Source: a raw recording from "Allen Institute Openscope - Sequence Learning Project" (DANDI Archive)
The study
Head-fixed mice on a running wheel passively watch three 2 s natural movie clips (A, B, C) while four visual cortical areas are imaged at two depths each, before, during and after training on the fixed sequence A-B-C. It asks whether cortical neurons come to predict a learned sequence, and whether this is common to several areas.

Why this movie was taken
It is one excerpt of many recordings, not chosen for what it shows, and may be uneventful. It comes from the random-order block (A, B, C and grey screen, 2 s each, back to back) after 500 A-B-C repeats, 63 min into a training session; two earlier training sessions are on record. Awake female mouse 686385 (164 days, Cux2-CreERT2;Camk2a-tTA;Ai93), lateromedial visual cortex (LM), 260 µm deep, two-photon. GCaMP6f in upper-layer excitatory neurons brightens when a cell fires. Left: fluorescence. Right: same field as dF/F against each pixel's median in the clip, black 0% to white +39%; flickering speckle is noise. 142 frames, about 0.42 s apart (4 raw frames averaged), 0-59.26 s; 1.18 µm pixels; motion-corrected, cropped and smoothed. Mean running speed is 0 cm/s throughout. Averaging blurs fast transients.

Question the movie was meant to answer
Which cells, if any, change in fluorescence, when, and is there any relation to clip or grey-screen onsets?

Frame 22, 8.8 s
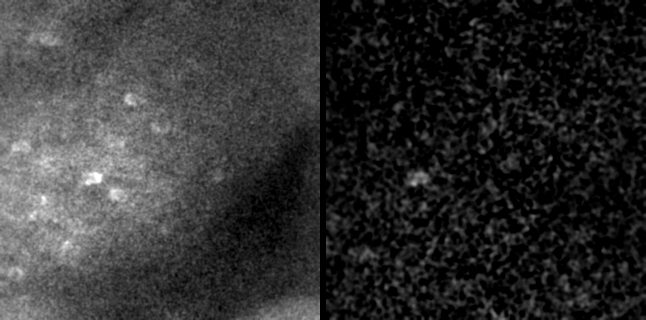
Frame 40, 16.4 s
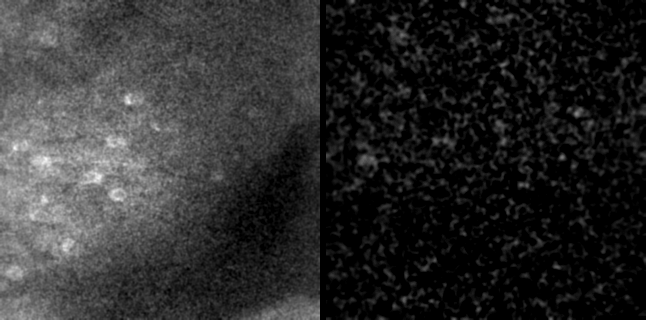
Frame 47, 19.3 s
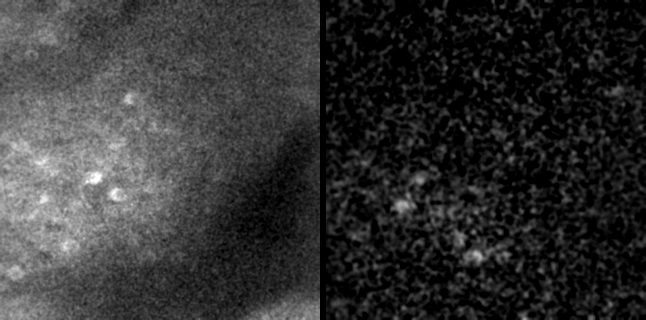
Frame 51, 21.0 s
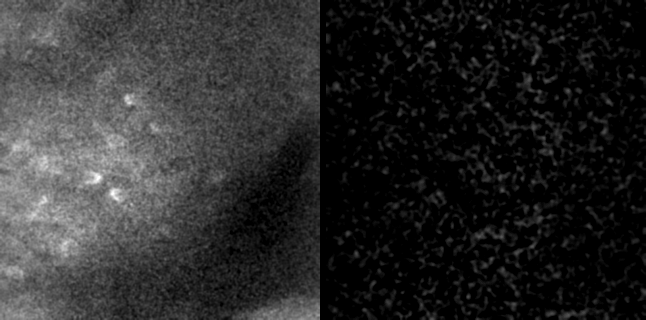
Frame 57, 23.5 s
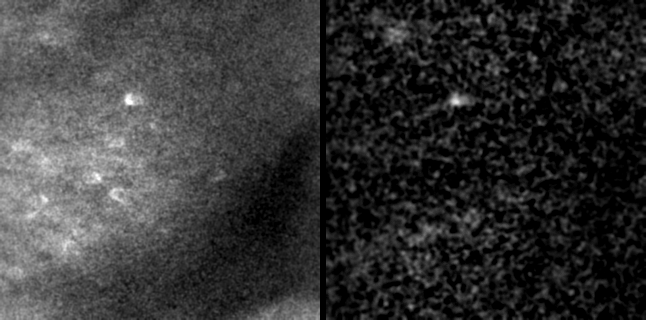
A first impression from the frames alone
The A-ending neuron starts firing almost at the switch itself, and possibly just before it. Several bursts appear in the very frame labelled at the switch (8.8, 18.9, 32.8 and 40.8 s). At 32.8 and 40.8 s the soma is already saturated, with dendrites lit, in that first frame. At 48.8 s the soma is already weakly raised, before the strong phase noted at 49.2-49.6 s. A response to A's removal or to the next image would need visual delay plus GCaMP6f rise time, leaving little room to saturate so early. This tilts the balance toward A's closing images or a timed expectation, which the notes left tied. The main weakness is timing: each frame averages about 0.42 s, and I do not know whether labels mark the start or middle of that window.

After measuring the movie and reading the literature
A neuron marks the end of clip A
One neuron in a mouse's higher visual cortex lit up at 8 of 9 endings of one film clip and at none of 20 other switches, very near the switch, but these 0.42 s averaged frames cannot show whether it began before the switch or what triggered it.

The test this claim most needs, raw 10 Hz frames with recorded stimulus times, could not be run. Nor could a pre-training comparison. Onset before the switch is therefore not shown.

What is seen is one LM soma that exceeds 3 SD at 8 of 9 endings of clip A and at 0 of 20 other switches, and at no time away from an A ending (permutation p = 1e-4). It does so before C, grey or B (7 of 7), but at only 1 of 2 A-to-A switches. Motion and running do not explain it, and three neighbours lack it.

The first reader's frame-level timing is right. The quoted frames are the first bright ones, with soma and dendrites lit at 32.8 and 40.8 s, and frame 117 is raised by 0.11. The inference was too strong. The soma reaches the display ceiling at only +27% dF/F, and if labels mark window starts these frames run to about 0.35 s after the switch. The record does not state the convention, and decoding could not settle it. Averaging four frames could by itself make a response after the switch look immediate; it could not make it specific to A.

Pooling endings helps, because they sample different phases. Fits with window-start labels give -0.12 s (-0.22 to 0.00), +0.03 s (-0.13 to +0.09) and +0.02 s (-0.12 to +0.20); window-centre labels make each 0.21 s earlier. Four cells that need the new clip's identity fit later, +0.22 to +0.48 s, though intervals overlap and they may answer later content. Single endings do not carry the claim: 1 of 7 excludes an onset after the switch, that one is clipped, and without it the interval reaches +0.14 s.

Two measurements go against A's closing images as the trigger. In 3 of 7 endings firing lasts beyond 0.7 s after the switch, once peaking there, and one A-to-A ending is silent. I still put closing images first (50%), with A's removal or the scene change next (30%); learned expectation (8%) is unsupported, since early timing cannot separate it from closing images. The cause is inferred throughout.

The effect was not repeated in any of 5 other movies; the cell could be sought in one, without a confident match. Firing locked to one moment of a natural clip is known in mouse visual cortex, nearest in PMC8397750. What remains is one LM cell whose moment is the end of a trained clip. No source paper was found.

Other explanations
1. Response to A's removal or the scene change after A, at short latency (about 30%). For: 3 of 7 endings have firing beyond +0.7 s; A>A is silent in 1 of 2; under window-start labels the bright first frames at 32.8, 40.8 and 48.8 s reach +0.33 to +0.37 s, ample for visual delay and indicator rise. Against: pooled fits are early; forcing onset at +0.10 s or later costs 6.3 chi-square units with all 7 endings, 3.6 without the clipped 40.8 s ending.
2. Learned timed expectation (about 8%). For: 500 A-B-C repeats that day, two earlier training sessions. Against: no test here separates it from closing images; no pre-training movie of this cell; 1 of 2 A>A silent.
3. Timing artefact (label convention, display lag, plane timing, 4-frame averaging) as the whole reason it looks early (about 10%). Convention alone moves the estimate 0.21 s. It cannot create A-specificity.
4. Motion, running, background: rejected (shift 0.2 px or less; speed zero; neighbours lack the effect).

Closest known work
Nearest: PMC8397750 (passages opened). Mouse V1 neurons fire in sparse episodes fixed in time within a repeated natural movie, with gain changing across weeks. Same: activity locked to one moment of a clip with variable gain. Differs: V1, a 30 s clip without cuts, no sequence training. Left as new: one LM cell whose moment is the end of a trained clip.
PMC10619982 (passages opened): narrow movie-fields in nearly all LGN/V1/AM-PM cells, V1 median 157 ms. Same: firing tied to short segments. Differs: other areas, one continuous movie.
PMC10849505 (passages opened): L2/3 V1 after ABCD training; raised activity when an omitted element was due; gray-period ramping already present at baseline. Same: timed expectation question. Differs: V1, 250 ms images.
PMC8060029 (passages opened): GCaMP6f calibration including the Cux2;Ai93 line; rise times not in the text read.
PMC13496207 (opening only): ramping in passive mice attributed to intrinsic timing.
PMC12094227 (opening only): omissions evoke no discernable spiking in mouse visual cortex.

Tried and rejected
Decoding the new clip's identity against lag to settle the label convention: rises between 0 and 0.4 s, fits either. All ROI onsets against lag: no single locking peak. Global brightness around switches: weak in the main movie. Matching the soma in rec_16015180: no confident match. Fixed-order movie rec_16015650: locked cells, but previous and next clip confounded. Fitting each ending alone: too loose to time any but the clipped 40.8 s burst.

